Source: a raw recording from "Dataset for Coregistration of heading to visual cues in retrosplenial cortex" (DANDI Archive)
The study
The authors image calcium activity in retrosplenial cortex of awake, head-fixed mice to ask how this region relates the sense of heading to visual landmarks. A motor turns an air-floated circular chamber with wall cues around the mouse, which walks along with the floor; its heading relative to the cues changes while its head stays still.

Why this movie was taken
It is one of many recordings, from a session in which the wall cues were swapped between recordings (here: stripes). Female mouse SKKS089 (TITL-GCaMP6s, Slc17a7-Cre) expresses GCaMP6s in excitatory neurons; cell bodies and neuropil brighten when neurons fire. One two-photon fluorescence panel in greyscale, 920 nm excitation, 1.82 µm per pixel (field about 690 µm). 180 frames, 0.3 s apart, 0 to 53.7 s, cut from a longer recording. Chamber still 0.0 to 3.8 s (heading about -35°), then turning at about 20°/s to the end; starting heading regained at 21.6 and 39.3 s. Each frame averages 3 raw frames, binned 2x2 and lightly smoothed, with fixed contrast; motion and bleaching uncorrected. Lighting during the clip is not recorded; the view may be rotated or mirrored. The clip was not chosen for its content and may be uneventful.

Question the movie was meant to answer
Does the activity of individual neurons or the neuropil change with chamber rotation or heading, and if so, where and when?

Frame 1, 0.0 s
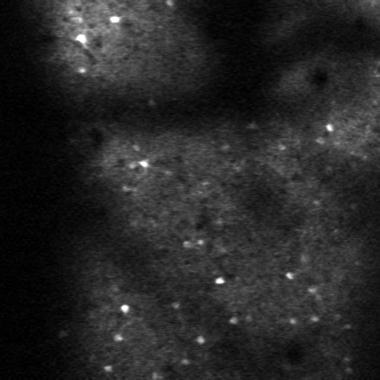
Excitatory neurons of retrosplenial cortex fill this field, their GCaMP6s reporting calcium that enters mainly when they spike. A single action potential's signal rises over a few hundred milliseconds and decays over roughly a second or more, so bursts appear as smeared flashes. Between the cell bodies, the neuropil pools calcium from labelled dendrites and axons, including any long-range excitatory axons that express the sensor. In other work, retrosplenial cortex receives heading signals from the anterior thalamus and visual input from visual cortex, and some of its neurons fire at preferred headings. Rotating the striped walls around a head-fixed mouse shifts visual heading without turning the head, so vestibular canals should report no turn; the test is whether cells follow the cues, the motion or the walking.

At this moment the chamber is still, with heading near -35°. About a dozen compact, roughly 10–20 µm cell bodies stand out strongly above a dim, grainy neuropil, with many fainter ones among them. One frame cannot separate firing from high resting calcium or strong sensor expression. The broad dark bands are probably shadows of surface vessels, and the small dark round gaps probably vessels diving into cortex; neurons beneath them may be active but go unseen.

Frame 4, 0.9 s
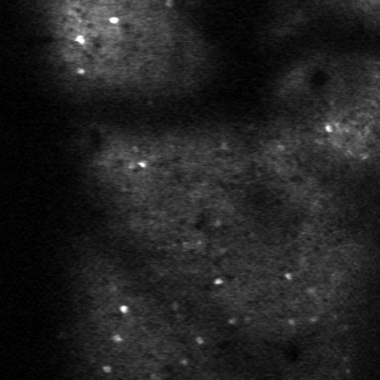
The network is quietening, or the focal plane is slipping slightly, while the chamber stands still, so rotation cannot be the cause. A neighbouring pair of cell bodies in the middle of the field loses GCaMP6s signal step by step over 0.9 s. Several faint cells fade too, and the neuropil around them dims. If this is calcium, the neurons were probably near the end of a burst that began before the clip, with pumps and exchangers now clearing calcium from somata and neurites.

Against a purely neural reading, the whole tissue shifts by a few micrometres, and the neuropil patch beside the brightest cell near the lateral vessel shadow grows grainier and brighter as the rest dims. A small tilt or depth change could do both; local axon or dendrite activity in that patch is the alternative.

Most of the brightest somata hold much of their signal, which fits high resting fluorescence or strong expression better than one brief burst, though sustained firing remains possible.

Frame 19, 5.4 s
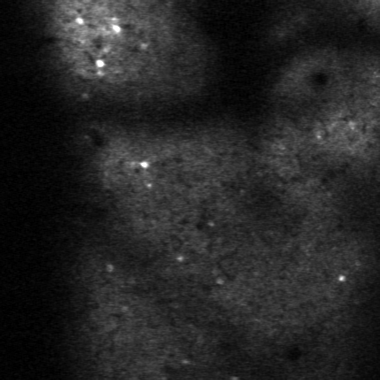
Retrosplenial neurons exchange one active group for another, and the handover starts before the chamber moves. Cells bright at 0.9 s lose signal over 2–4 s, a pace that fits GCaMP6s decaying after firing stops. Most of the lower group and the cell by the lateral neuropil patch sink close to background. This corrects my earlier view that most bright somata reflected high resting fluorescence; only the bright cell below the broad vessel shadow stays steady enough for that.

Above that shadow, new somata are already rising at 2.7–3.0 s, and one becomes among the brightest by 3.9 s, with neuropil recovering across the field from its low at about 2.4 s. Rotation cannot have started this; walking, arousal or ongoing network activity might have. A cell in the opposite lower part climbs until 5.4 s, after about 30° of turning, but its rise also began by about 2.7–3.6 s in the still chamber. Rotation therefore did not start it, though cues or motion may have added to it. Neuropil makes no clear step when the chamber starts to turn. The vessel landmarks barely move, which argues against a large sideways shift, though a small depth change remains possible.

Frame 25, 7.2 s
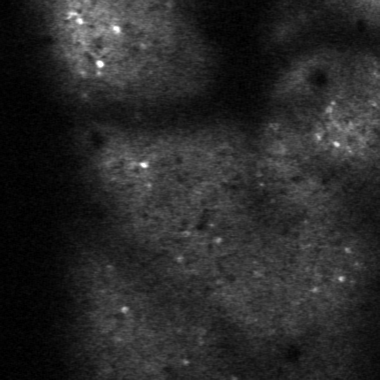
Retrosplenial cortex recruits a second, scattered group of neurons almost in step, after about a second in which the active set changed little. Between 6.6 and 7.2 s, separate somata brighten in the middle of the field, on both sides of its lower part and in the lateral neuropil patch. One lateral cell goes from indistinct to strongly bright in about 0.6 s, as fast as a GCaMP6s burst. Neuropil rises by roughly 10–15% within 0.3 s at 6.9 s, not only around that cell but on both sides of the broad vessel shadow and across the lower field. A brief increase in activity shared by much of the network, perhaps with walking or arousal, fits better than local neurites alone.

The chamber has now turned nearly 70°, so heading or motion could drive this, but nothing marks this moment in the steady rotation. The tissue moves by less than 1 µm sideways; some vessel gaps look sharper, so a small depth shift may contribute.

The lower cell that began rising before rotation now fades despite steady turning, which weakens a simple motion response. The brightest cells above the vessel shadow stay bright, suggesting repeated firing rather than one decaying transient.

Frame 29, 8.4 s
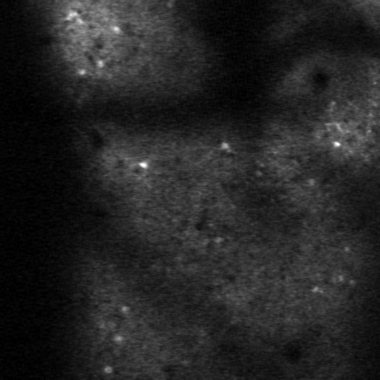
Retrosplenial neurons hand over to another set as the chamber turns from about 70° to 93°. Just below the broad vessel shadow, a nearly invisible cell rises steadily from 7.5 s, and two cells in the lower field, on the side away from the lateral patch, climb with it. Several members of the 7.2 s group fade, consistent with calcium clearing after brief firing. Above the shadow, the brightest cells also dim, so the repeated firing I inferred has probably slowed or stopped; a neighbour about 35 µm away brightens by 8.1 s.

Such opposite changes argue against a uniform brightness shift. A small depth change could still swap cells, but the central vessel gap changes shape back and forth while these rises are steady, and two bright cells hold their signal. In the lateral patch, thin branching neurites stand out by 8.4 s while one nearby soma fades, so soma and neuropil signals partly separate.

Successive groups could reflect heading tuning, but only recurrence after a full turn would test it.

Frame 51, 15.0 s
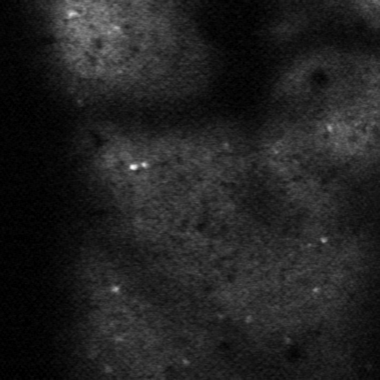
Retrosplenial neurons keep passing activity from one sparse set to another as the chamber turns from about 93° to 226°. In the lateral region, a soma undetectable at 8.4 s is faint at 9.6 s, peaks near 11.7 s and is still visible at 15.0 s. That outlasts one brief GCaMP6s transient, so it probably fired for a second or more. A thin structure beside it brightens later, possibly its neurite or a neighbour's. A cell about 20 µm from the steady bright soma below the vessel shadow appears at 11.7 s, outshines it by 12.9 s and stays bright, while the steady soma dims. That weakens my high-resting-calcium reading of the latter.

Meanwhile most bright somata above the shadow fall silent, as does the lateral patch's brightest cell, and its fine neurites fade. Diffuse neuropil persists, so somatic firing changes more than the background.

Staggered onsets during steady turning fit heading tuning but also spontaneous bursts. Tuned cells should return one turn later, near 28 s for the lateral cell and 30 s for the newer one.

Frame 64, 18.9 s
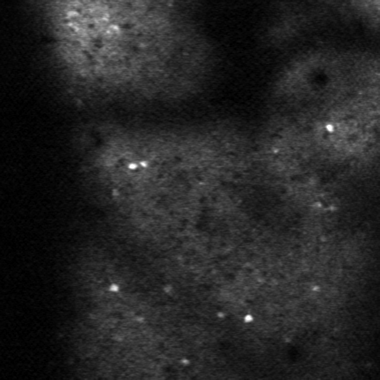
Retrosplenial cortex recruits two well-separated neurons almost together, after about 260° of turning. A cell in the lower part of the field stays faint through 16.2 s, while one in the lateral neuropil patch, roughly 380 µm away, has been dimly lit since about 13 s. Both are strongly bright by 16.8 s and remain so at 18.9 s, so each probably fired a burst and kept firing. The bright cell across the lower field also climbs over 16.2–17.7 s, several fainter somata rise, and neuropil brightens by nearly 10% over most of the field at 16.5–16.8 s.

This near-synchrony suggests a shared input, perhaps walking or arousal. A depth shift is a weak rival, because the dark nucleus-sized gaps and vessels keep their pattern through the onset and the tissue moves only about 1 µm. The long-active lateral soma meanwhile fades toward background as two other cells near it emerge by 18.9 s.

The patch cell is not the one that fired near 7 s, which lies about 33 µm away; its position matches the soma that was bright there at 0.0 s and faded before rotation. It has therefore been active at two headings about 100° apart, which argues against a single narrow preferred heading. The lower cell would need to return near 34.5 s.

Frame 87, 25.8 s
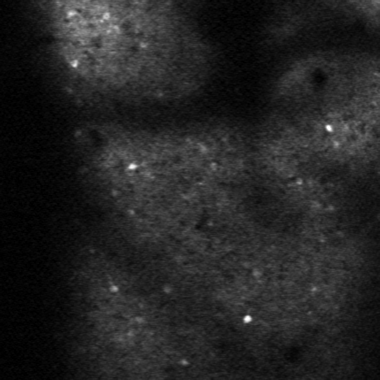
Retrosplenial neurons now divide into sustained and changing activity as the chamber passes its starting heading and turns about 85° beyond it. The lower soma and lateral-patch soma recruited together at 16.8 s remain strongly bright, so they probably keep firing across about 180° of turning. This weakens narrow heading tuning and makes my 34.5 s return test less sharp; prolonged or state-linked firing fits too.

One of the adjacent pair below the vessel shadow fades to near background by 24.6 s, after about 9 s in which both were bright, while its partner stays bright. The cell across the lower field dims until about 22 s. Calcium decay after slowing or ended firing would explain both.

From 22–26 s, fainter somata emerge one after another in the middle, the lateral region and above the shadow, where one is bright by 25.8 s. In the lateral patch, the cell that lit near 7 s lights again at 25.2 s, within about 15° of its first heading, though more weakly and briefly. That is what heading tuning predicts, but the cell below the shadow that rose from 7.5 s stays dark at the matching heading. One recurrence among several silent cells is only weak support.

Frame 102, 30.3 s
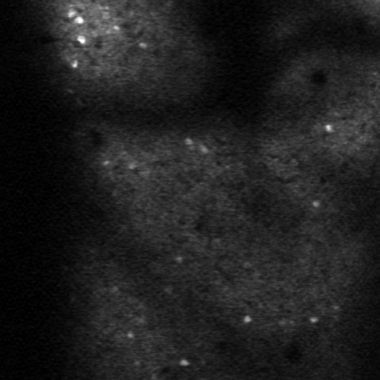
Retrosplenial cortex recruits another scattered group of neurons as the chamber turns from about 85° to 177° past its starting heading. Two somata above the vessel shadow and one lateral cell become bright between 27.3 and 28.2 s, as fast as GCaMP6s bursts. An adjacent pair of bodies just below the shadow, about 30 µm apart, climbs more gradually to 29.4 s. The lateral cell has lost about a third of its signal by 30.3 s; its onset falls near the predicted 28 s, but it lies about 70 µm from the cell that fired near 12 s, which stays near background.

That failed return argues against heading locking, and other evidence agrees. The remaining bright partner below the shadow fades after 28.2 s, and neither member returns strongly near 30 s. Somata above the shadow light up at headings where most fell silent on the first turn.

The lower soma stays active but dimmer, after about 270° of turning. At 29.4 s the tissue shifts by about 3 µm; small lower cells appear while the lateral-patch cell and one soma above the shadow dim, and the latter two rebound by 30.3 s, so a brief depth shift probably contributes. Diffuse neuropil changes little.

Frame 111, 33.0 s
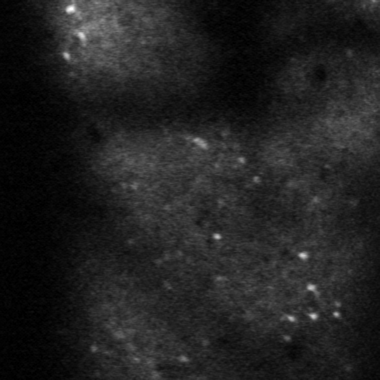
Retrosplenial neurons appear to change over again as the chamber turns from about 177° to 231° past its starting heading, but tissue movement explains part of it. A soma in the middle of the field goes from near background at 30.6 s to strongly bright by 31.8 s, a cell lateral to it follows, and a row of three lower lateral somata strengthens between about 31.2 and 32.1 s. These rises are compatible with GCaMP6s bursts. The lower soma and lateral-patch soma fade together by about 30.0–31.8 s, a gradual loss that calcium clearance alone could produce.

From about 31.2 s, however, the fine pattern of dark nucleus-sized gaps also starts to change while the tissue hardly shifts sideways, so the focal plane is probably sliding. Between 32.4 and 32.7 s the vessels and somata jump by about 8 µm, the fine-grained neuropil above the shadow blurs, several somata there vanish, and by 33.0 s new cells appear laterally, one with a short process. A depth change is the simplest cause.

The joint fading may therefore be partly loss of focus. The joint onset at 16.8 s is different: the tissue was steady then, so shared input still fits. Heading tuning cannot be judged from these latest swaps.

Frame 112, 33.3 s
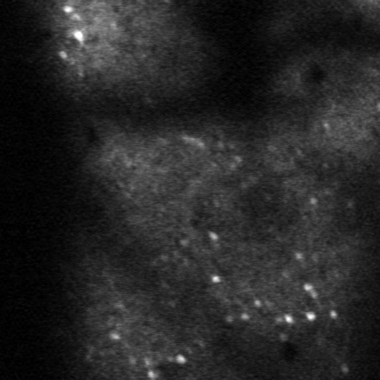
Retrosplenial activity is probably rising across the field while the brain is still moving under the objective, so individual cells remain hard to read. Vessel gaps and persistent somata shift together by roughly 5–7 µm in 0.3 s. A soma barely visible in the lower middle becomes bright, and several others emerge below it and toward the lower edge. Neuropil brightens by about 10–15% on both sides of the vessel shadow, and many more somata gain signal than lose it, which fits a burst shared by many neurons. Yet a lateral soma dims sharply and a small one nearer the vessel shadow is lost, too fast for GCaMP6s to clear, so a depth change or tilt also moved the focal plane onto some cells and off others.

In awake mice, walking and postural effort can shift the brain within the skull, a likely cause here, though the body is unseen; the same effort or arousal could drive the shared burst. The chamber turned only about 6°, making a heading-driven swap unlikely. The "short process" on the lateral cell now looks partly like a separate body, perhaps a neighbouring soma or thick dendrite brought into focus.

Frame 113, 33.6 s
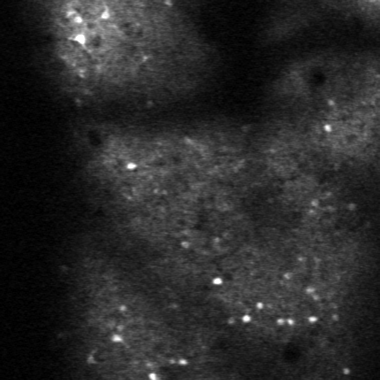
The brain moves back toward its earlier position while a large, scattered group of retrosplenial neurons lights up. Vessel gaps and persistent somata return by another 6 µm or so, to within about 4 µm of where they lay before the jump, and cell outlines lose the diagonal smear they had at 33.3 s. Above the vessel shadow, the neuropil regains its fine texture, with small dark round spots that are probably sensor-free nuclei or unlabelled cells, so the focal plane is probably returning as well.

A soma just below the shadow goes from near background to among the brightest in 0.3 s, and another appears above it. Refocusing explains some of this: a soma in the middle of the field loses about half its signal and several lateral cells dim in the same interval, too fast for calcium clearance. It does not explain everything, because several lower somata now bright were dark at 30.3 s, before the large slide, and neuropil rises further across most of the field. These neurons therefore probably fired during the movement, as walking or arousal might make them do. Several of them were also bright at 0.0 s, at a heading well over 100° away, which argues against heading as the cause.

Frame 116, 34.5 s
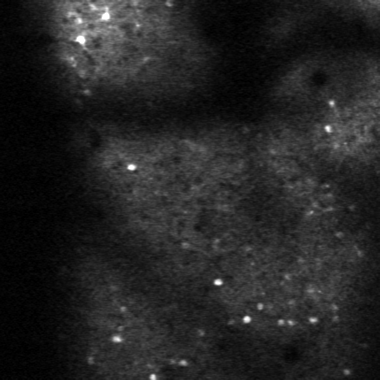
Retrosplenial tissue has nearly stopped moving, so slower fluorescence changes are easier to read as calcium again. Vessel gaps and persistent somata drift only about 2 µm in 0.9 s, and the pattern of dark gaps and vessels again resembles that before the large movement, so the focal plane has largely returned rather than settled at a new depth. The soma that appeared just below the vessel shadow at 33.6 s stays bright; it is the partner that was bright from about 13 to 28 s.

In the lateral patch, a soma about 45 µm from the steady bright one climbs from clearly visible to brighter. Neuropil over most of the field instead dims by about 10–15%, along with several lower somata, at a pace compatible with calcium clearing after the burst that accompanied the movement. Thin neurites sharpen laterally as adjacent cell bodies fade, so slow tilt or depth drift could still contribute.

The chamber turns only about 18°. The lower soma and the steady patch soma are both bright again for my 34.5 s test, in the same positions as at 16.8 s. This is compatible with heading tuning but weak evidence for it, since both had stayed bright through most of the preceding turn and now share a burst with many other cells.

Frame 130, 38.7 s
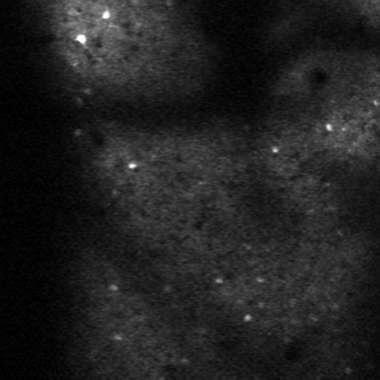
Retrosplenial neurons quieten over most of the lower field while a few cells fire, as the chamber turns from about 260° to just short of two full turns. A soma between the vessel shadow and the lateral patch lights up by 35.1 s, and one across the lower field climbs until about 36 s. Both then fade over roughly 2–3 s, as expected of GCaMP6s bursts. Both match, in position, cells that were most active from 16.8 to 19 s, so they recur about one turn later, at headings of roughly 260–310°. This is the best evidence so far for heading dependence, although the lower one was already partly active from 13 s on the first turn, and two cells are few.

The lower cluster and surrounding neuropil dim gradually, and the patch soma that rose at 34.5 s fades too, fitting calcium clearance after the burst at 33.3–33.9 s. The tissue slips about 4 µm sideways at 35.1 s and returns by 36.6 s, coinciding with the two rises, but its fine texture is preserved, so refocusing is an incomplete explanation.

Somata above and just below the shadow stay bright throughout about 85° of turning, which favours sustained activity or high resting signal over narrow heading tuning.

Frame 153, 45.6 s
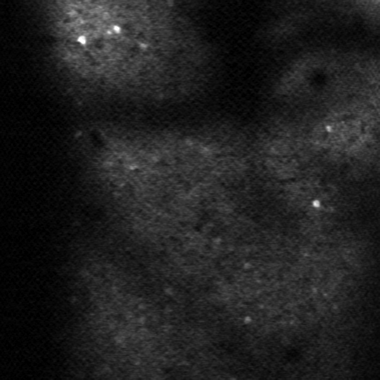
Retrosplenial neurons stay sparse and change over gradually as the chamber passes its starting heading a second time and turns about 125° beyond it. Above the vessel shadow, one bright soma fades between 41.1 and 43.2 s while a neighbour about 30 µm away, emerging by 39.9 s, becomes bright. The tissue drifts by only 2–3 µm, so successive firing fits these opposite changes better than a large movement, though slow depth drift remains possible.

The soma just below the shadow and the lower-middle pair also fade over seconds, as when firing stops and calcium clears. The former's decline corrects my earlier suggestion that high resting signal kept it bright; one soma above the shadow still holds steady.

A lateral cell goes from near background at 43.2 s to bright by 44.4 s and is brighter at 45.6 s, while the patch soma rebounds only briefly. It is the same cell that lit at 27.6–28.2 s, now about 30° earlier in the turn. It was silent on the first turn, when a different cell about 70 µm away fired, so its recurrence fits loose heading dependence at best. Diffuse neuropil shows no comparable surge.

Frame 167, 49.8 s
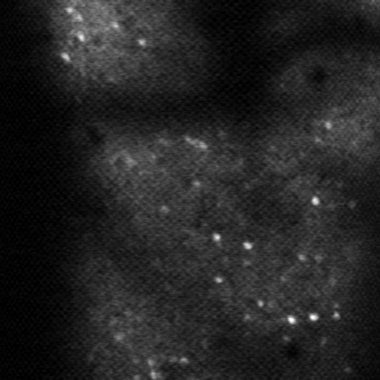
Retrosplenial neurons recruit their largest scattered group in several seconds as the chamber turns from about 125° to 210° past its starting heading for the second time. A lower lateral soma goes from faint at 46.2 s to strongly bright by 47.1 s, and its neighbour about 40 µm away follows by 49.2 s. In the lower middle, one soma brightens until about 48 s and then fades, while another roughly 30 µm away is faint from 47.7 s and strong by 49.8 s. Such staggered, opposite changes fit successive GCaMP6s bursts.

Much of this group is the one lit at about 31–33 s: the row of lower lateral somata, the soma in the middle of the field, a cell lateral to it and the joined pair just below the shadow all return, one turn later. But the tissue moves again too. Vessels and somata jump about 5 µm at 47.1 s, return, then shift about 6 µm by 49.5 s, the central vessel gap blurs, and the fine texture comes to resemble that of 32 s. Returning heading and returning focal plane therefore coincide, and the recurrence cannot prove tuning.

The lateral cell that lit by 44.4 s stays bright through over 100° of turning, favouring prolonged firing over narrow tuning.

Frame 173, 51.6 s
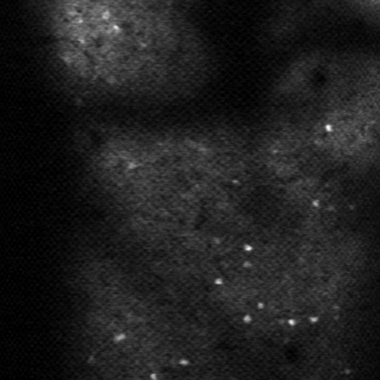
Retrosplenial neurons exchange part of their active set by 50.7 s, then hold a nearly stable set that slowly dims, as the chamber turns from about 210° to 246° past its starting heading. A soma in the middle of the field drops from bright to near background in about 0.9 s, while two lower-middle somata and the lateral-patch soma climb. The rises suit GCaMP6s bursts, but that loss is fast for calcium clearance.

Movement probably drives much of the exchange: the tissue shifts back by about 4 µm, the central vessel gap sharpens, several somata above the shadow fade as dark nucleus-sized spots stand out, and a thin neurite appears beside a lower soma. The fine texture returns toward its usual pattern, and the patch and lower-middle somata that were lost during the 31–33 s slide are among those that come back. A shift at headings resembling the last turn's large movement makes recurring brain motion a real rival to heading tuning.

Afterwards the vessels nearly stop. The lateral cell lit since about 44.4 s dims from 50.4 s, more like firing winding down, while one lower-middle soma stays strongly bright.

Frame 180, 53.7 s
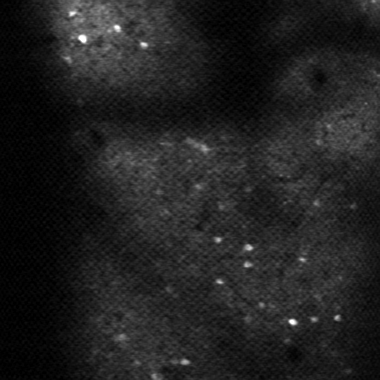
Retrosplenial neurons recruit another group in a staggered sequence as the chamber turns from about 246° to 288° past its starting heading. Above the vessel shadow, two somata strengthen from 51.9 s, a third emerges by 52.8 s and is among the brightest by 53.1 s, and a fourth follows by 53.7 s. In the lower middle, the partner of the persistently bright soma climbs, then two more cells rise, while others dim. The vessels hardly move sideways, but the fine texture drifts again toward the pattern seen at about 32 s, so successive GCaMP6s bursts and a slow depth change probably act together. An elongated structure about 40 µm long brightens below the shadow; it is the joined pair of bodies seen on the previous turn, active or drifting into focus.

The lateral-patch soma loses most of its signal by 52.8 s, together with a lower-middle soma. These are the two cells that lit at 16.8 s, near this same heading, and that also faded together at 30–32 s, when the plane was sliding. Their loss opposes tight heading locking only if focus is not the cause.

Diffuse neuropil changes little. Across the clip, sparse somatic turnover is clear and many cells can be matched between turns, but only a few repeat near the same heading, so heading tuning remains unproven.

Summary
Retrosplenial excitatory neurons took turns being active in small, scattered groups. Their GCaMP6s signals rose within about a second and faded over seconds, as expected of spike bursts followed by calcium clearance. Turnover began by 2.7–3.0 s, with the chamber still, and continued through nearly three turns. A lateral soma was active at about 9.6–15 s. Two somata about 380 µm apart became strongly bright together at 16.8 s, while the tissue was steady, so shared input fits; they faded together near 30–32 s as the focal plane began to slide. The brain jumped about 8 µm at 32.7 s and returned by about 34 s. The clip's largest shared brightening, of many somata and neuropil, came with that return (33.3–33.9 s) and decayed over seconds. Weaker movement came at 35.1–36.6 s and 46.8–50.7 s.

Many cells can be matched across turns once tissue shift is allowed for. The focal plane came back after the large movement, then drifted again from about 47 s.

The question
The movie answers this partly: individual neurons and neuropil change clearly, but I cannot tie most changes to rotation or heading. Somata were already exchanging activity at 0.9–3.9 s, before rotation, and neuropil made no clear step when the chamber started; that still period is a short baseline. Neuropil instead rose and fell across the whole field: it dropped about 20% over the first 2.4 s, rose 10–15% at 6.9 s and about 25–30% at 33.0–33.9 s.

A few cells recurred near the same heading one turn later: a lateral-patch cell at 7 and 25 s (about 60° and 75°), two others at about 17–19 and 35–36 s, and more loosely a lateral cell at 28 and 44 s. Others did not: the 12 s lateral cell and the cell below the shadow at 8.4 s never fired strongly again. Among cells active on both of the first two turns, about as many reversed their heading profile as repeated it. The group at 31–33 s returned at 47–50 s, but so did the focal plane. Several cells bright at 0.0 s lit again at 33.6 s, at a very different heading, which points to shared bursts. Prolonged signals (16.8–30 s) argue against narrow tuning in those cells.

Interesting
1. Neighbouring neurons hand over. Just below the vessel shadow, one of two somata about 20 µm apart dominates until 12 s, both are bright from about 13 to 22 s, and the other alone from 24.6 to 28 s and again at 33.6–41 s. The long overlap argues against simple mutual inhibition; different tuning or different inputs fit better. Confidence in the handover is high, in its cause low. Imaging many turns in both directions would test it.

2. A shared burst accompanied the large brain movement. Several lower somata were dark at 30.3 s, bright at 33.6 s and then decayed in place, so refocusing alone is unlikely. Walking or arousal could drive both brain motion and firing. Confidence in real firing is moderate, in the cause low. Tracking the paws and pupil alongside a calcium-independent red label would test it.

3. Brain movement recurred at overlapping turn phases (about 220–245° and 150–235° past the starting heading). Chamber mechanics or stepping could push the brain once per turn, mimicking heading tuning. With two episodes confidence is low, and two other recordings from the study, one from this mouse, show smaller shifts with no once-per-turn pattern. Tracking paw force and red-channel motion over many turns would test it.

